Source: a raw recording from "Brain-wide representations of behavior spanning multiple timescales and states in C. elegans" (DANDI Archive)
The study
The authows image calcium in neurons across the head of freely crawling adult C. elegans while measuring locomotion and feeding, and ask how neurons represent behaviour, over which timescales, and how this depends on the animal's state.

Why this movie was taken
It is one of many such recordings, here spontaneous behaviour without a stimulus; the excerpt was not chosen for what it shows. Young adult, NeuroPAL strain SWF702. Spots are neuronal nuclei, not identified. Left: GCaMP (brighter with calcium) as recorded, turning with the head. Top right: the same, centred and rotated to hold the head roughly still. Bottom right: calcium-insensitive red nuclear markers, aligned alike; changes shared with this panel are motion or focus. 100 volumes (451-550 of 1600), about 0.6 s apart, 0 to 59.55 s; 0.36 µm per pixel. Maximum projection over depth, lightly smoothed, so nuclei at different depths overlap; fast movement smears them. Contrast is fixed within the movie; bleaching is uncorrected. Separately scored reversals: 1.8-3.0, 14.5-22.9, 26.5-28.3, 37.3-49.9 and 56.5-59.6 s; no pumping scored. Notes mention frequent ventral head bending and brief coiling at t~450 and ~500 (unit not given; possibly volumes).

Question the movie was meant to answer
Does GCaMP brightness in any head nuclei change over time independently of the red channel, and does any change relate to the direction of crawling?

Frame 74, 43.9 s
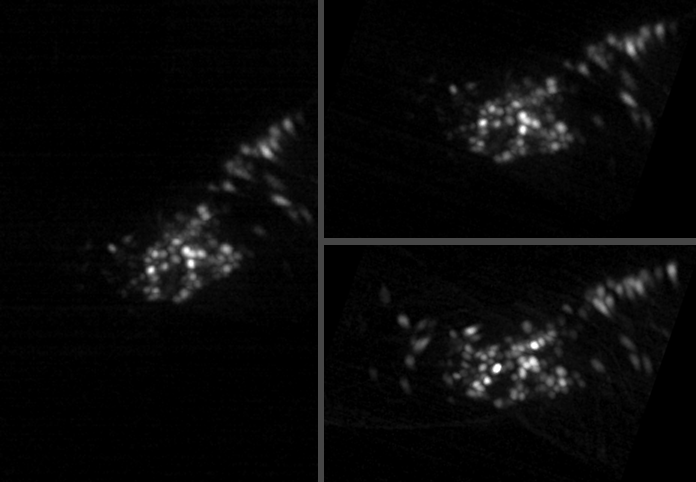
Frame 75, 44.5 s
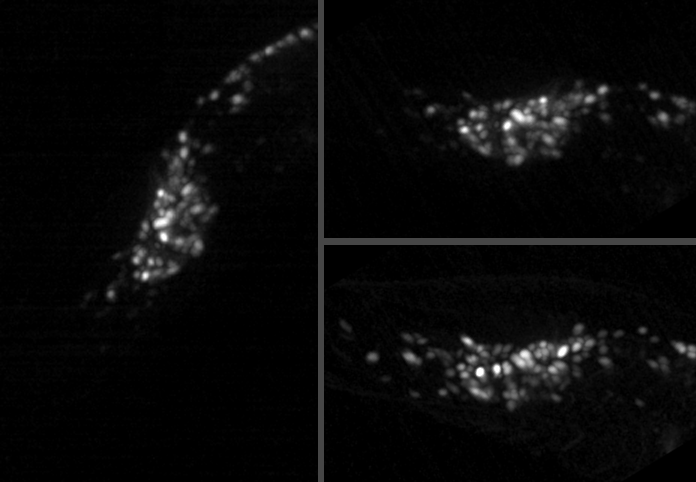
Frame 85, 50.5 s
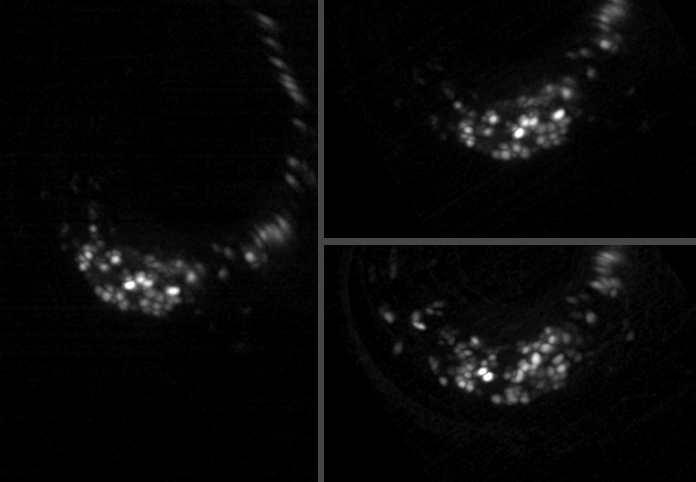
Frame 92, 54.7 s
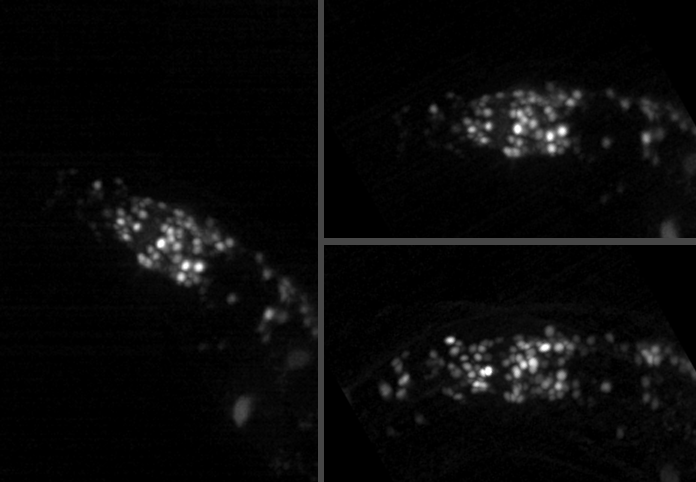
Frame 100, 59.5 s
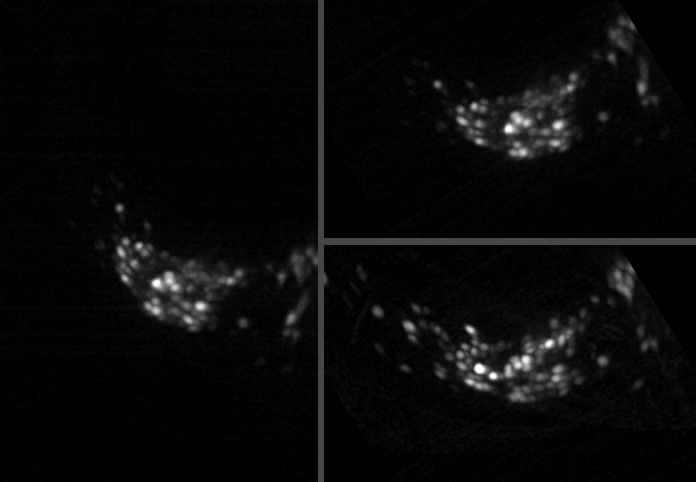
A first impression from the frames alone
A late-reversal neuron outlasts the reversal, turn and chain decay, and may scale with reversal length. Frames: this cell rises late in backing, stands out at 45.7-50.5 s, and is still bright at 54.1-54.7 s beside the recovered pair, after the chain has faded; it stands out again at 59.5 s. After the shorter 14.5-22.9 s reversal a similarly placed cell brightened only moderately by 21.1 s and was already declining at 23.5 s. The longer reversal lasted 12.6 s against 8.4 s. Inference: it may integrate time spent backing and hold a trace of it into the next run. Only two events support this, and the match of the cell across them is not certain.

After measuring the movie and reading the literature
A backing-active worm neuron that fades slowly afterwards
In one crawling worm an unidentified head neuron brightened more during a 12.6-second backward crawl than during an 8.4-second one and stayed bright for seconds afterwards, but two long events, with other shorter ones not following length, cannot show that it measures how long the worm backed up.

The tests this claim most needs could not be run: many reversals of different length, the cell's identity, and head curvature. One that could, a leaky-integrator fit, found no bounded timescale.

A worm that backs up switches on its reversal circuit, turns, and runs forward. The first reader picked out a nucleus at the rear of the head ganglion that seemed to come on late in a long reversal, outlast it, and perhaps record how long the animal had backed.

The cell is real. I followed it by hand in 93 of 100 frames, with partial support from a registration driven by the red channel. In the 12.6 s reversal it stays low for about 4 s, climbs to near the display cap, and is still near 640 raw units 4-6 s after backing ends. Local red rises only about 25%. The rise exceeds that of the 8.4 s reversal on 3 of 3 scales, by 2.2 to 4.1 times.

The rest weakens. The cell is late in only 1 of the 2 long reversals. It outlasts the first one clearly by raw or red-corrected signal, less by ganglion normalisation, and not by the patchy flow trace. Across all five reversals, length does not order the responses: the last, recorded for 3.1 s, gave as large a raw rise as the 8.4 s one, and the two shortest gave none that was clear. Raw rises at equal elapsed time agree, as an integrator predicts, but corrected ones do not.

Is slow fading special? In this worm two central reversal nuclei also stayed high after the long event, one of them near the cap. In other worms the brightest reversal region kept at least a quarter of its rise in only 3 of 9 cleanly measurable events, from 3 of 4 worms. This cell's 68% is thus high for the sample, but the cells compared are not the same. Cell dynamics, indicator decay in the nucleus, or later behaviour could each produce it; none was tested.

Depth projection can mix neighbouring nuclei and mostly affects the first event, where motion is worst, so it may exaggerate the contrast. Clipping and bleaching would reduce it. A one-minute excerpt can by chance hold two events ordered by length.

The source paper could not be opened. The nearest paper opened, PMC13246447, already splits RIM activity by reversal length over 738 reversals. What is left as new is a possible trace of reversal length carried into the next run by an unidentified cell: not excluded, not supported, and about 8% likely.

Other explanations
1) Leaky integration of backing time or distance (about 15%). For: 2 of 2 long events ordered by length, the two shortest reversals gave no clear rise, equal raw rise at equal elapsed time. The second reversal began slowly (mean -0.01 mm/s over 36-39 s), which could delay a distance integrator. Against: the 3.1 s event, flat first 4 s of the second event, unbounded tau.
2) Turn- or head-bend-linked neuron (about 15%). For: late climb, high through the 50-54 s bends, frequent ventral bends in the notes. Against: early rise in the first event. The needed test, regression on head curvature, was not run.
3) Artefact (about 10%): maximum projection over depth can mix P with overlapping nuclei; smeared frames (9.6, 16.2-18 s), ambiguous ones (22.3, 29.5 s) and flow dropouts affect event 1 most, and could lower its peak and exaggerate the contrast. Against: hand and flow agree on event 2; local red rises only about 25%.
4) Display cap and excerpt: clipping lowers the second peak, so cannot create the contrast; bleaching would also lower it. A 60 s excerpt of about 16 min can by chance contain two events ordered by length.

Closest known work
Nearest opened: PMC13246447 (opened in part; Nat Neurosci 2026). Same: whole-brain NLS-GCaMP7f/NeuroPAL imaging of moving worms; RIM activity aligned to reversal start and split by reversal length (Fig. 6b, n=738) and speed (Fig. 6c), with significant differences after onset; SMDV, RIV and RMDV active at the turn. Differs: identified cells, many events; the captions read do not test a trace of reversal length into the next run. Left as new: only the possibility of such a trace in an unidentified rear-ganglion cell, which is untested here.
PMC8570696 (opened in part): RIM, an "integrating neuron", is active in reversals, correlates with reversal speed (earlier work cited) and lengthens reversals. Differs: behavioural genetics.
PMC13277833 (opened in part): neurons integrate repeated aversive stimuli over seconds to minutes. Differs: repeated reversals driven through AIB, AVA or RIM did not raise speed as the aversive state does.
PMC10836760 (source): tried, not available.
PMC7014571, PMC8439659: abstracts only.

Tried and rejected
- My first draft said that slow persistence was seen in 5 of 5 other movies. Rechecking a check against the reversal times removed windows overlapping the next reversal, leaving 3 of 9 events with at least 25% retained; the claim is narrowed.
- My first draft said red lacked the rise; it rises about 25%.
- The negative slope in event 1 depended on one misplaced point (22.3 s).
- Flow registration as primary trace for P: dropouts in event 1. An early wrong position for P on the flow reference was corrected by the maps.
- Integrator fits did not bound tau.
- Position-based counterparts in other worms: no secure match.
- Chain green/red ratio: too crude, so it neither supports nor refutes chain decay.
- Not run: head curvature, event statistics over the full 1600 volumes, NeuroPAL identity.
- No repeated or spliced frames seen (frame differences 4.3-10.0).

